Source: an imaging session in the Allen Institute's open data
# A motor cortex neuron that fired after the deadline

A mouse could earn water by activating one chosen neuron in its motor cortex. The neuron fired strong bursts, but mostly a few seconds after the trial had been lost, when they were worth nothing. The mouse won 16 of 72 trials and did worse towards the end.

The surrounding circuit was far from indifferent. Its cells answered single sub-millimetre movements of the water spout, grew more active as those movements piled up, and separated drinking from licking a dry spout. One cell that was almost continuously active at rest was silent at the start of the task and took five minutes to return. The session shows a patch of cortex that responded to each stage of progress towards reward, while the one cell that controlled that progress did not become any more active.

## The circuit and the task

Layer 2/3 of motor cortex receives input from sensory cortex and thalamus and passes it to the deeper neurons that influence movement. Its excitatory cells are connected to each other and held in check by local inhibitory cells. A brain–computer interface asks whether such a network can find, by trial and error, a state that switches on one arbitrary member.

The mouse was a four-month-old male whose excitatory neurons made the calcium indicator GCaMP6s, which brightens when a cell fires. Twenty-nine cells, picked by the experimenter, were imaged about 19 times a second, 125 micrometres deep in primary motor cortex. Nearly four minutes of rest preceded about 19 minutes of task. Activity is given here as the percentage by which a cell's brightness exceeded its baseline. Seven cells with few events served as a gauge of the background glow from surrounding tissue.

Each trial began with the spout withdrawing and a tone. Whenever the chosen cell, the conditioned neuron, exceeded a brightness threshold, the spout advanced in steps of 0.68 mm. Nine steps within ten seconds made water available. A pause of at least four seconds followed, during which the neuron could not advance the spout.

The protocol also scheduled about 2.5 seconds of blue light, labelled as photostimulation, after every trial. The image dimmed slightly at those times, so something was switched. The records do not say where the light was aimed, or whether an unnamed virus injected at surgery had made any cells sensitive to it.

In the published version of this task, mice usually improve within tens of trials, and the conditioned neuron's activity roughly doubles by trial 40 (Daie and colleagues, 2026, preprint). There the threshold lay at the cell's median resting brightness. Here it began about a third higher, which probably made the task harder. Everything measured below comes from this one session, and the cell nicknames describe individuals, not established types.

## 1. The conditioned neuron burst most often just after failure

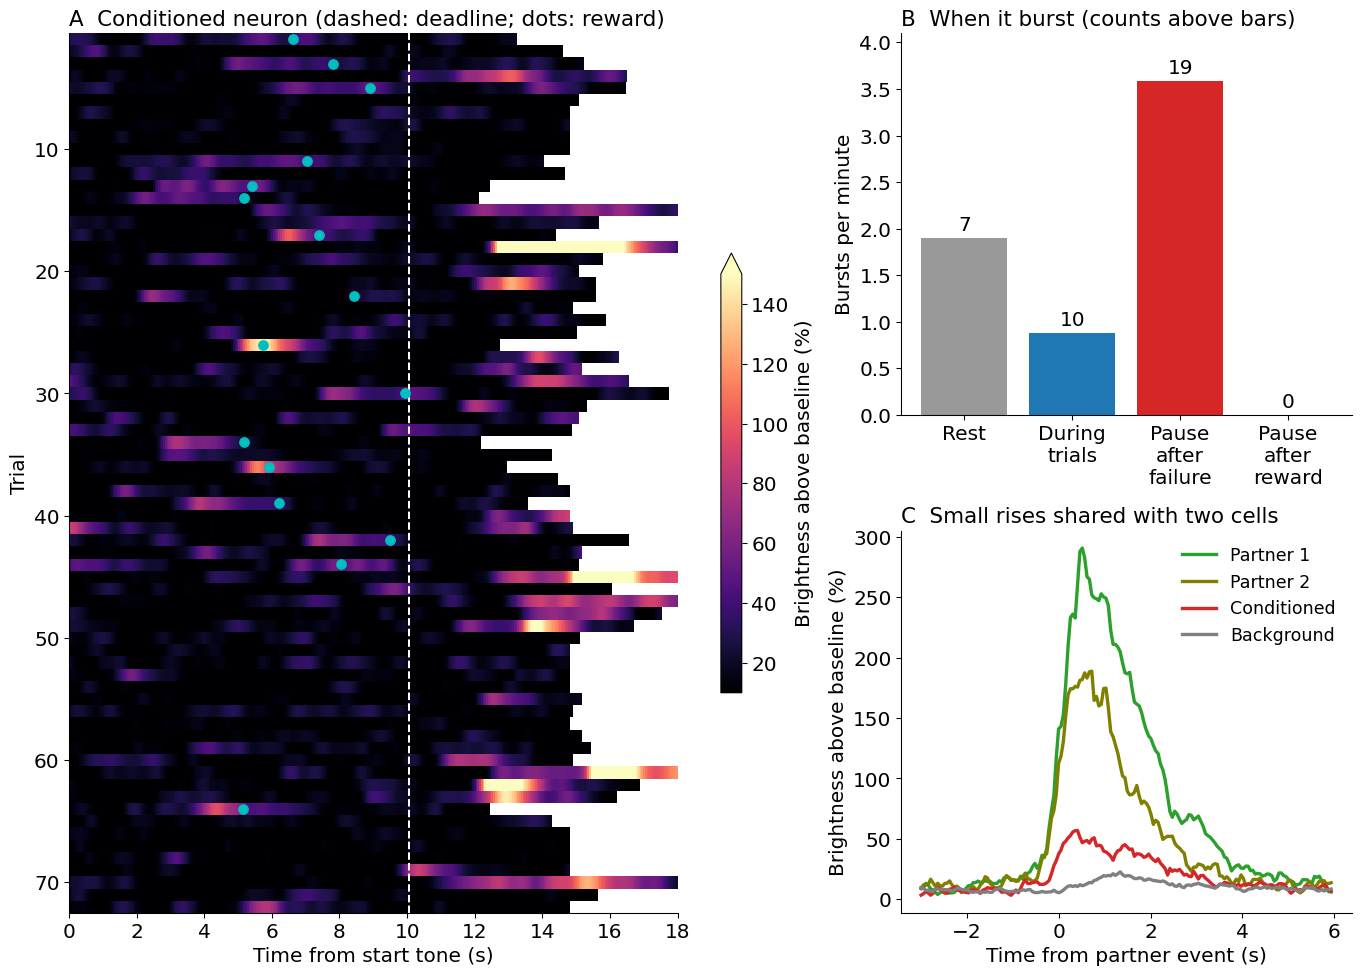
The neuron showed no sign of learning. Its mean activity during trials was 15%, 15% and 12% in successive thirds of the session. The mouse won 15 of the first 44 trials and one of the last 28. The cell's baseline faded by 17%, but the threshold was lowered by 15% and stayed between about 50% and 60% above baseline. Fading is therefore unlikely to be the whole reason for the decline.

The timing of its bursts, meaning rises to at least 70%, was far from random (panels A and B). It gave 10 during trials, or 0.9 per minute, and eight of those fell in trials that were won. It gave 19 in the pauses after failures, or 3.6 per minute, beginning a median of 2.8 seconds after the deadline. It gave none in the pauses after rewards, which totalled about two minutes. At rest it had produced 1.9 per minute. The five largest bursts of the task, reaching 160% to 420%, all followed failures. The largest within a trial reached 145%, though a burst there brought the spout in, which may have cut it short.

The next trial waited for the neuron to quieten, so bursts lengthened their own pauses. That does not explain the excess: in the fixed first 4.2 seconds after the deadline the rate was 4.3 per minute (p < 0.001 against trials). The contrast grew with burst size, from twofold when rises of 50% were counted to more than sixfold for rises of 100%. By either of those two criteria, the rate after failure was not clearly above the resting rate. Trials may therefore have held the neuron down, rather than failure exciting it.

A plausible mechanism is release from inhibition. After the deadline, activity in the cells that follow the spout ebbed, and any inhibition they recruited would have ebbed too. After a reward, drinking kept the network busy. This is a guess, since no inhibitory cells were recorded and the neuron was not clearly suppressed by spout movements.

The scheduled light is a real rival, because the bursts clustered around its end. If it inhibited the cortex, they could be a rebound, although 10 of the 19 began before it ended and none followed it on rewarded trials. It could also have told the mouse that the trial was over, or acted differently on a mouse that was not drinking.

## 2. Most rewards came with an event in a pair of partner cells

Many wins needed no large burst. The conditioned signal peaked at a median of only 70% on rewarded trials, and these modest rises had company. Two other cells, its partners, fired together intermittently through the task (correlation 0.73). At their 36 large events, the conditioned signal stood at a median of 52%, against its usual 10%, while the background reached only 14% (panel C above). During the task it correlated with the two partners at 0.41 and 0.37, and with no other cell above 0.13.

A large event in at least one partner occurred in the last four seconds of 11 of the 16 successful trials, but in only 13% of matching stretches of failed trials. The partners were not simply reacting to the spout. They also fired in the pauses, when it stood still, and the conditioned signal rose with them there too.

The conditioned signal thus seems to have had two sources. One was a moderate rise shared with the partners. The other was a large burst that did not need them: eight of the twelve task bursts above 100%, and all four at rest, came without a partner event.

The partners may belong to an ensemble that excites the conditioned neuron weakly, or all three may share an input tied to a particular movement. It is also possible that a dendrite or neighbouring cell from that ensemble lay within the measured outline, so that some rewards were earned by another cell's light. These recordings cannot separate the possibilities.

## 3. The circuit noticed single steps of the spout

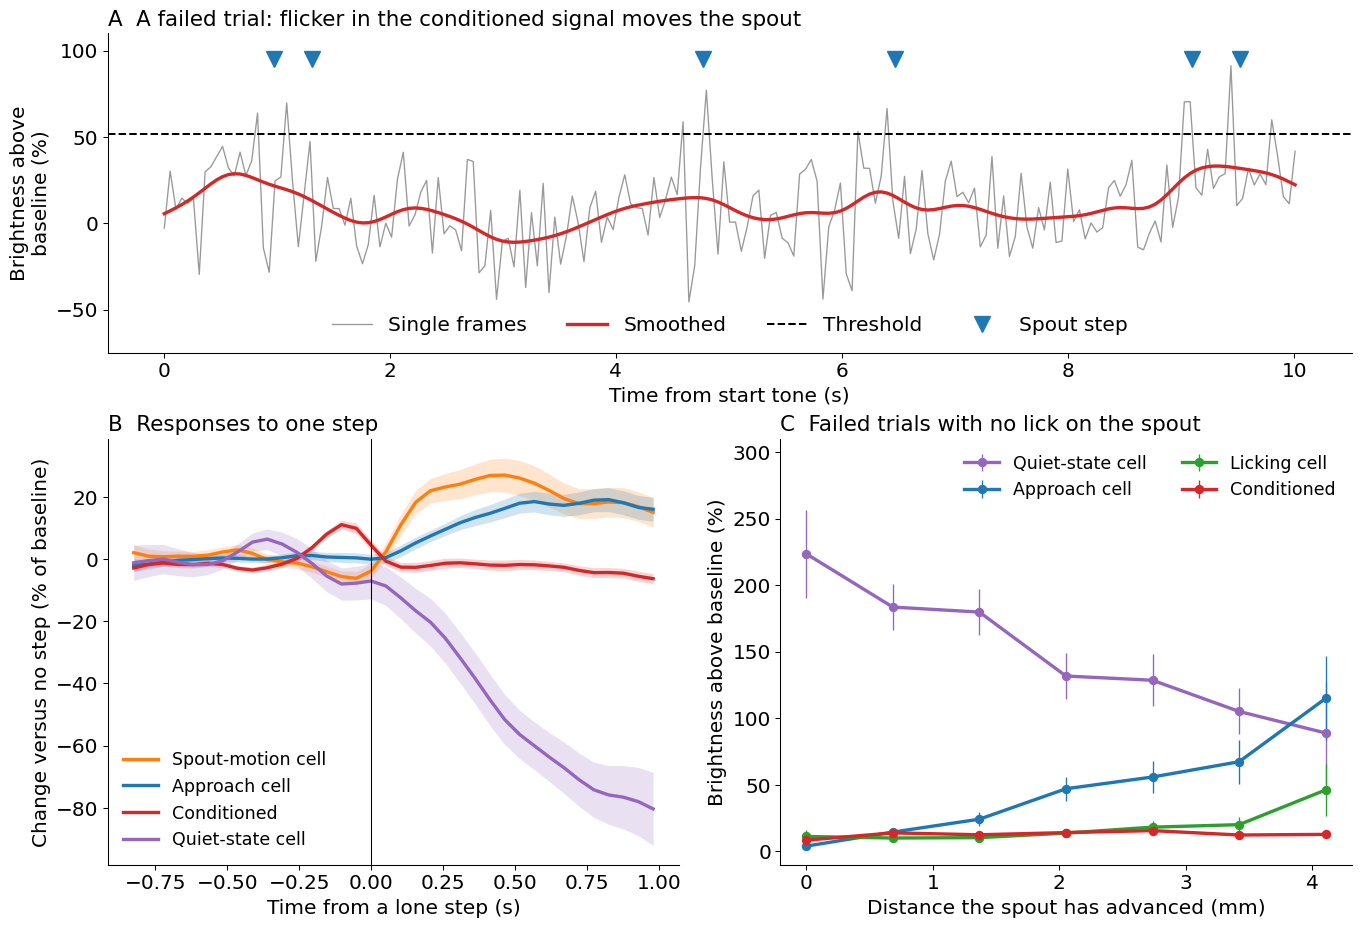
The conditioned signal was noisy enough that individual image frames often crossed threshold (panel A). Failed trials still delivered an average of 4.5 of the nine steps required. For 96% of those steps, the signal smoothed over about half a second remained below threshold. The steps were not pure chance, since a small rise made it easier for noise to cross. They came five times as often in the brightest fifth of moments as in the dimmest, or twice as often when brightness was judged with the background removed. The mouse's feedback thus mixed the neuron's activity with background glow and noise, which may have hindered learning.

This accident also provided a useful probe, because the spout moved at irregular moments. There were 82 lone steps with little conditioned activity and no licking. Compared with step-free moments at the same point in other trials, these excited seven of the other 28 cells and suppressed one, whether or not the background was subtracted (panel B).

One of the seven, a spout-motion cell, rose by an average of 21 percentage points over the next second and was half way there within about 0.15 seconds. It also responded at the start of each trial, when the spout withdrew and the tone sounded. That response averaged 95 points after a reward, when the spout had the whole distance to travel, and 48 after a failure, although among failures it did not clearly scale with distance. Its speed suggests a sensory signal, from sound or from the whiskers. In the published apparatus, a pole on the spout provides whisker feedback.

The conditioned neuron gained nothing measurable from a step. Its signal showed the brief flicker that triggered the movement and then no reliable change, even when steps followed by further activity were included. News of progress reached this patch of cortex quickly, but it did not excite the cell that could have produced more progress.

## 4. Activity climbed as the spout advanced and faded when it stopped

Because failed trials stalled at different distances, the spout's progress can be separated from the mere passage of time. In 51 failed trials without a lick on the spout before the deadline, nine cells grew more active as it approached and one grew less active, after allowing for elapsed time, slow drift and background.

The clearest, an approach cell, rose from 4% with the spout at its start to 47% after three steps and 115% after six (panel C above). The conditioned neuron stayed between 8% and 16% over the same range. Together, the other cells predicted in held-out trials whether the spout was nearer or farther than usual for that moment, with a correlation of 0.49, well above chance.

Much of this climb reflected recent movement rather than distance, probably because responses to successive steps added up in the slowly fading indicator. With the spout four to six steps in, the approach cell averaged 66% within two seconds of a step but 35% once the spout had stood still for longer. In 30 failed trials that ended at least four steps in, it fell from 62% to 11% within four seconds of the deadline, although the spout stayed put. Allowing for steps in the last two or three seconds cut the population's prediction to between 0.1 and 0.25, at or barely above chance. The approach cell kept about half of its correlation with position.

That cell gained 18 percentage points per step in the first 44 trials and the same in the last 28. The late run of failures was thus not a period in which the circuit stopped registering the spout.

The mouse's own movement probably contributed too. The brain itself shifted by up to about two micrometres as the spout neared, which suggests that the mouse was changing posture or preparing to lick. Allowing for that motion alone reduced the approach cell's correlation with position from 0.51 to 0.35, and removed most of it in three other cells. The likeliest reading is a mixture of responses to each step and growing movement, perhaps with some expectation. In a different interface task, neurons in higher visual cortex responded more strongly as a cursor under the mouse's control neared its goal (Clancy and Mrsic-Flogel, 2021).

## 5. Different cells marked approaching, licking and drinking

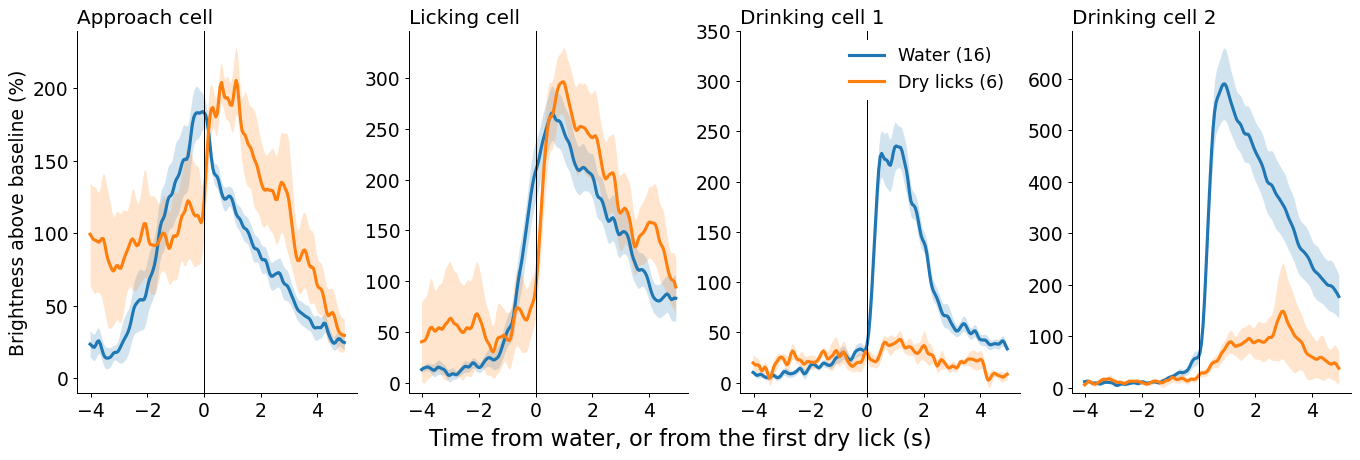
Twelve of the 29 cells were active above both chance and background in the two seconds after water arrived, though only four were more active than in the second before it. The clearest cells came on in sequence. The approach cell reached half its peak 1.5 seconds before the water and began to fall as soon as it came. A licking cell reached half its peak 0.4 seconds before, about when the tongue first touched the spout. Two drinking cells followed, 0.3 and 0.4 seconds after the water.

On six failed trials the spout came close enough for the mouse to lick it dry. The licking cell responded as strongly then as it did with water, peaking at roughly 300% in both cases. The approach cell stayed high for a second or so instead of falling.

The first drinking cell drew a sharp line. It reached 160% to 390% after every one of the 16 rewards and never exceeded about 80% during dry licking. The second peaked at a median of 740% with water and 100% without, although one dry bout drove it to 510%.

These cells could be receiving a signal about taste or reward. They could equally follow swallowing or sustained rhythmic licking, since rewarded bouts held 9 to 16 contacts in two seconds and dry bouts, five of which overlapped the scheduled light, only one to six. In either case, the local network had a reliable marker of success. The first drinking cell responded fully to the lone late reward, after more than five minutes without water, so the decline in performance was not accompanied by loss of that marker.

## 6. The busiest resting cell was silent early in the task

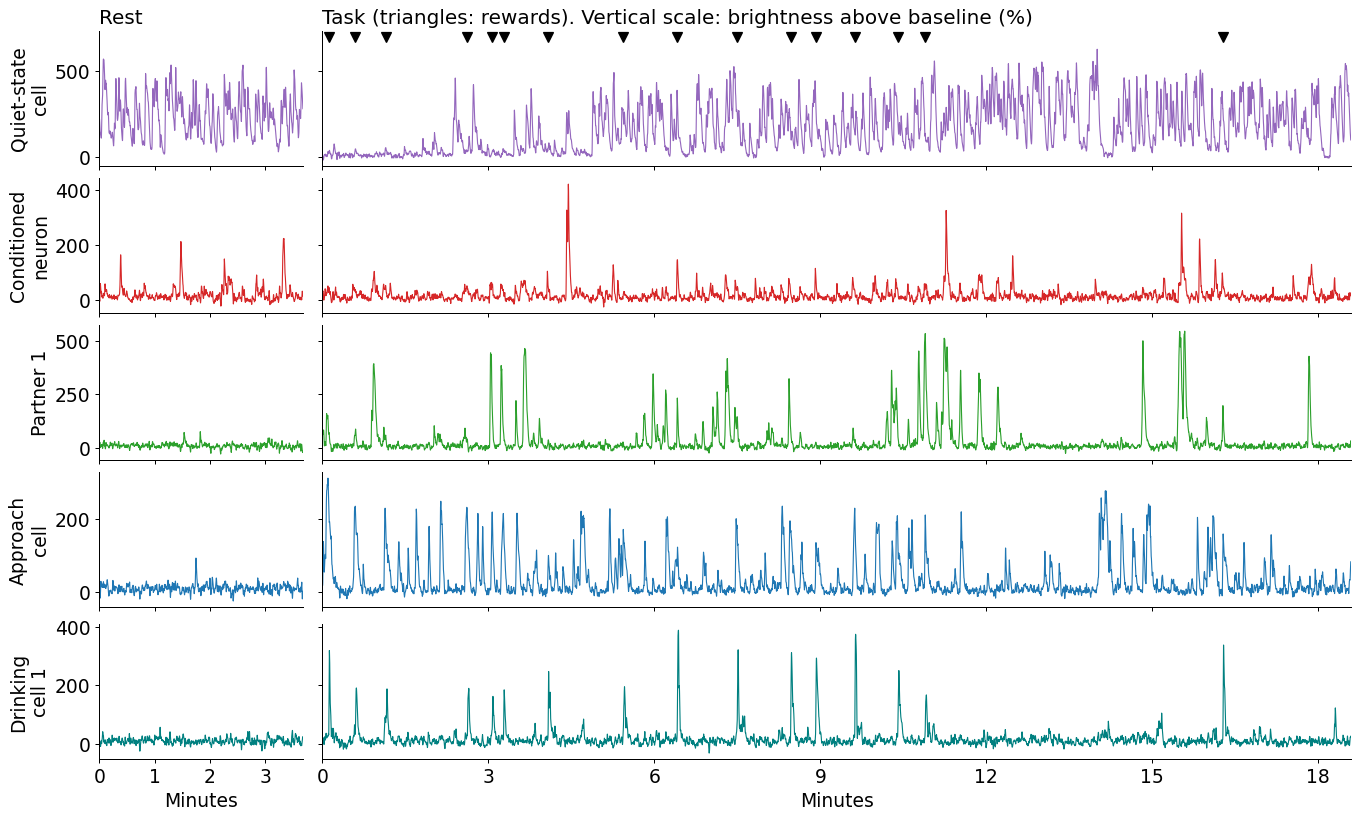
One cell behaved in the opposite way to most of the others. At rest it was above twice its baseline brightness 86% of the time, and it supplied 41% of all resting events in the sample. It was already silent when the task began, after a 40-second gap in imaging, and in the first two minutes it was above that level less than 1% of the time. It returned in fits, resumed sustained firing at about five minutes, and was active 79% of the time after minute eleven. Loss of focus is an unlikely cause, since the typical cell was 17% brighter in those first two minutes than at rest.

This quiet-state cell also yielded on a scale of seconds. It was the one cell suppressed by a lone step, averaging 58 percentage points below its level without a step over the next second. It dimmed from about 220% to 90% as the spout advanced six steps. Once it had resumed firing, it fell from about 260% to 80% in the four seconds after a reward, continuing a decline that began during the spout's final approach. Because the indicator fades slowly, the underlying fall in firing was probably more abrupt.

Suppression by movement is well documented in this layer. In whisker motor cortex, about half of layer 2/3 neurons reduce their firing as whisking begins (Sreenivasan and colleagues, 2016). The striking feature here is a near-total silence lasting minutes, pauses included. Sustained inhibition during high arousal, relaxing as the mouse settled, would fit, but arousal was not measured.

The cell was not a simple gauge of giving up. It resumed firing six minutes before the rewards dried up. From trial 21 onward its activity at the start of a trial did not predict the outcome (p = 0.33), though only nine of those trials were won. Nor was it unusually active when the conditioned neuron burst after a failure. The two cells were both active at rest, but they did not appear to obey a single switch.

## 7. The task's ensembles were nearly absent at rest

The median cell produced 0.3 clear calcium events per minute at rest and 2.0 per minute in the task, and was active about 1% and 8% of the time respectively. Twenty-two of these 29 hand-picked cells had more frequent events in the task, and seven had none at rest. The task mainly added active cells rather than swapping them: those liveliest at rest tended to stay active, and event rates in the two periods correlated at about 0.5.

A typical task event rose by about 130 percentage points and lasted 1.6 seconds at half height, while the largest tenth exceeded about 320. Events this large probably reflect bursts of spikes, with single spikes going undetected.

The tightest task partnerships had no resting counterpart. The correlation between the conditioned neuron's two partners was 0.73 in the task and 0.03 at rest. For the two drinking cells it was 0.68 and 0.06. In both cases the cells were almost silent at rest.

Across all pairs, the resting pattern of correlations resembled the task pattern only weakly (0.23). But the two halves of the rest period agreed no better with each other (0.14), whereas equally short stretches of the task agreed at 0.55 to 0.76. Rest thus held too little activity to reveal a stable pattern of its own. The task's groups probably depend on inputs that arrive with particular movements and sensations, although four minutes of rest could easily miss rare spontaneous episodes.

## What the session suggests

The neurons here registered steps towards reward and the reward itself, yet the conditioned neuron's activity did not grow. Three features may have worked against it. Its strongest bursts came when they could not be rewarded. Its rewarded activity was often a modest rise shared with other cells. And about a third of the spout's journey could be covered with hardly any activity at all.

One session cannot show which of these mattered, or what part the light played. It does suggest a testable idea: a neuron's liveliness at rest may be a poor guide to how easily it can be conditioned, because trials can recruit cells that were nearly silent at rest while holding down some that were active.

